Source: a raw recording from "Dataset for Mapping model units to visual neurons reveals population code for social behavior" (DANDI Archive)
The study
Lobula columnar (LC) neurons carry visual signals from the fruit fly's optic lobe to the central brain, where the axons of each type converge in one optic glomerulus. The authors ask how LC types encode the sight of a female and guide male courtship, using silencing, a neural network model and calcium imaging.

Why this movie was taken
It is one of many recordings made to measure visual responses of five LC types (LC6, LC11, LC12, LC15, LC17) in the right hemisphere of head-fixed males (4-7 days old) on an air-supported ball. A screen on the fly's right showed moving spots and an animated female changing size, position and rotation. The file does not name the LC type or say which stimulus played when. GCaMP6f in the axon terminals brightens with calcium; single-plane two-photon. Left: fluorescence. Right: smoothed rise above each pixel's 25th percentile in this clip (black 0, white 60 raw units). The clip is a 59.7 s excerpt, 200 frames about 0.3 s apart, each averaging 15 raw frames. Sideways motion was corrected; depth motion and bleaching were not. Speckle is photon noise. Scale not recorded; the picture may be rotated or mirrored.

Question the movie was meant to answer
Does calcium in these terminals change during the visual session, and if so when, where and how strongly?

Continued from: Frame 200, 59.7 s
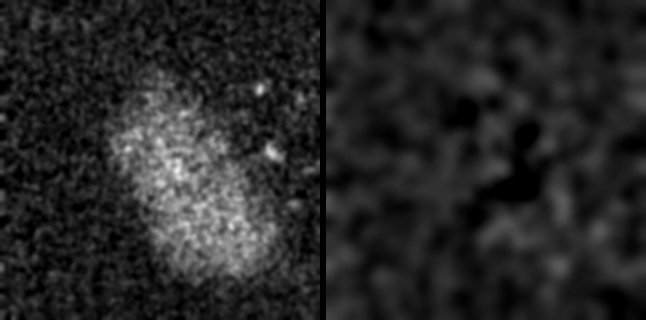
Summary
LC neurons view small parts of visual space and send their axons to one glomerulus, where depolarisation opens calcium channels, driving transmitter release and brightening GCaMP6f. Here the terminals were mostly at rest for the first 34 s, apart from two weak shared rises: nearly 20% above rest at 1.8–2.4 s and about 10% at 28.5–29.1 s. Four strong episodes followed. The first, from 34.8 to 37.2 s, had two peaks without recovery between them; the others began at 40.2, 42.3 and 45.0 s. The middle two cleared within about a second and a half; the first and last lasted just over two, the last ending piecemeal. A central band and a flank patch rose together, while a rim point and the end opposite the flank followed a different course, sometimes before and sometimes after. Between episodes the signal returned close to rest, as expected if pumps and buffers cleared the calcium. From 47.4 to 59.7 s only weak responses were likely, at 49.8–50.1 and 57.0–57.3 s.

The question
Yes for calcium, no for its cause. At 40.2 s GCaMP6f jumps on the flank and in the middle while unlabelled tissue stays dark and neurites remain visible; by 43.8 s it is back to flicker, as at 0.0, 25.2 and 59.7 s. Averaged over the glomerulus, the strong rises peak at about 30–33% above rest, and about 50% at 42.6–42.9 s, when the flank more than doubles; brightest spots clip, so local peaks are lower limits. The neurites do not dim consistently during rises, which argues against movement as their cause, though depth was not recorded. Without stimulus or behaviour timing, the movie cannot show that these are visual responses.

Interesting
1. Two groups of terminals take turns. The rim point leads at 34.8, 42.3 and 45.0 s, the flank and centre at 36.0 and 40.2 s. An object crossing receptive fields would recruit different axons in turn, even though most LC glomeruli lack a detectable retinal map (PMC5293491). I am fairly confident of the alternation, not its cause. Map small spots across visual space, then label single LC axons and image their terminals.

2. The background light fell gradually and returned abruptly near 18 and 29 s, perhaps because something dark grew on the screen. The terminals rose weakly with the second fall only. In two other recordings of this dataset some rises also accompany such falls. Background light might serve as a crude stimulus clock; confidence is low. Test it against the stimulus log and a blank screen.

3. The strong episodes cluster within about 12 s after half a minute of near-quiet. This could reflect a preferred stimulus, a spontaneous bout or behaviour: in other flies walking suppresses small-object responses in LC11, LC12 and LC15 glomeruli but not significantly in LC6 or LC17 (PMC9651947). The clustering is clear, its meaning is not. Record ball motion, repeat the sequence, and co-express a calcium-insensitive red marker.

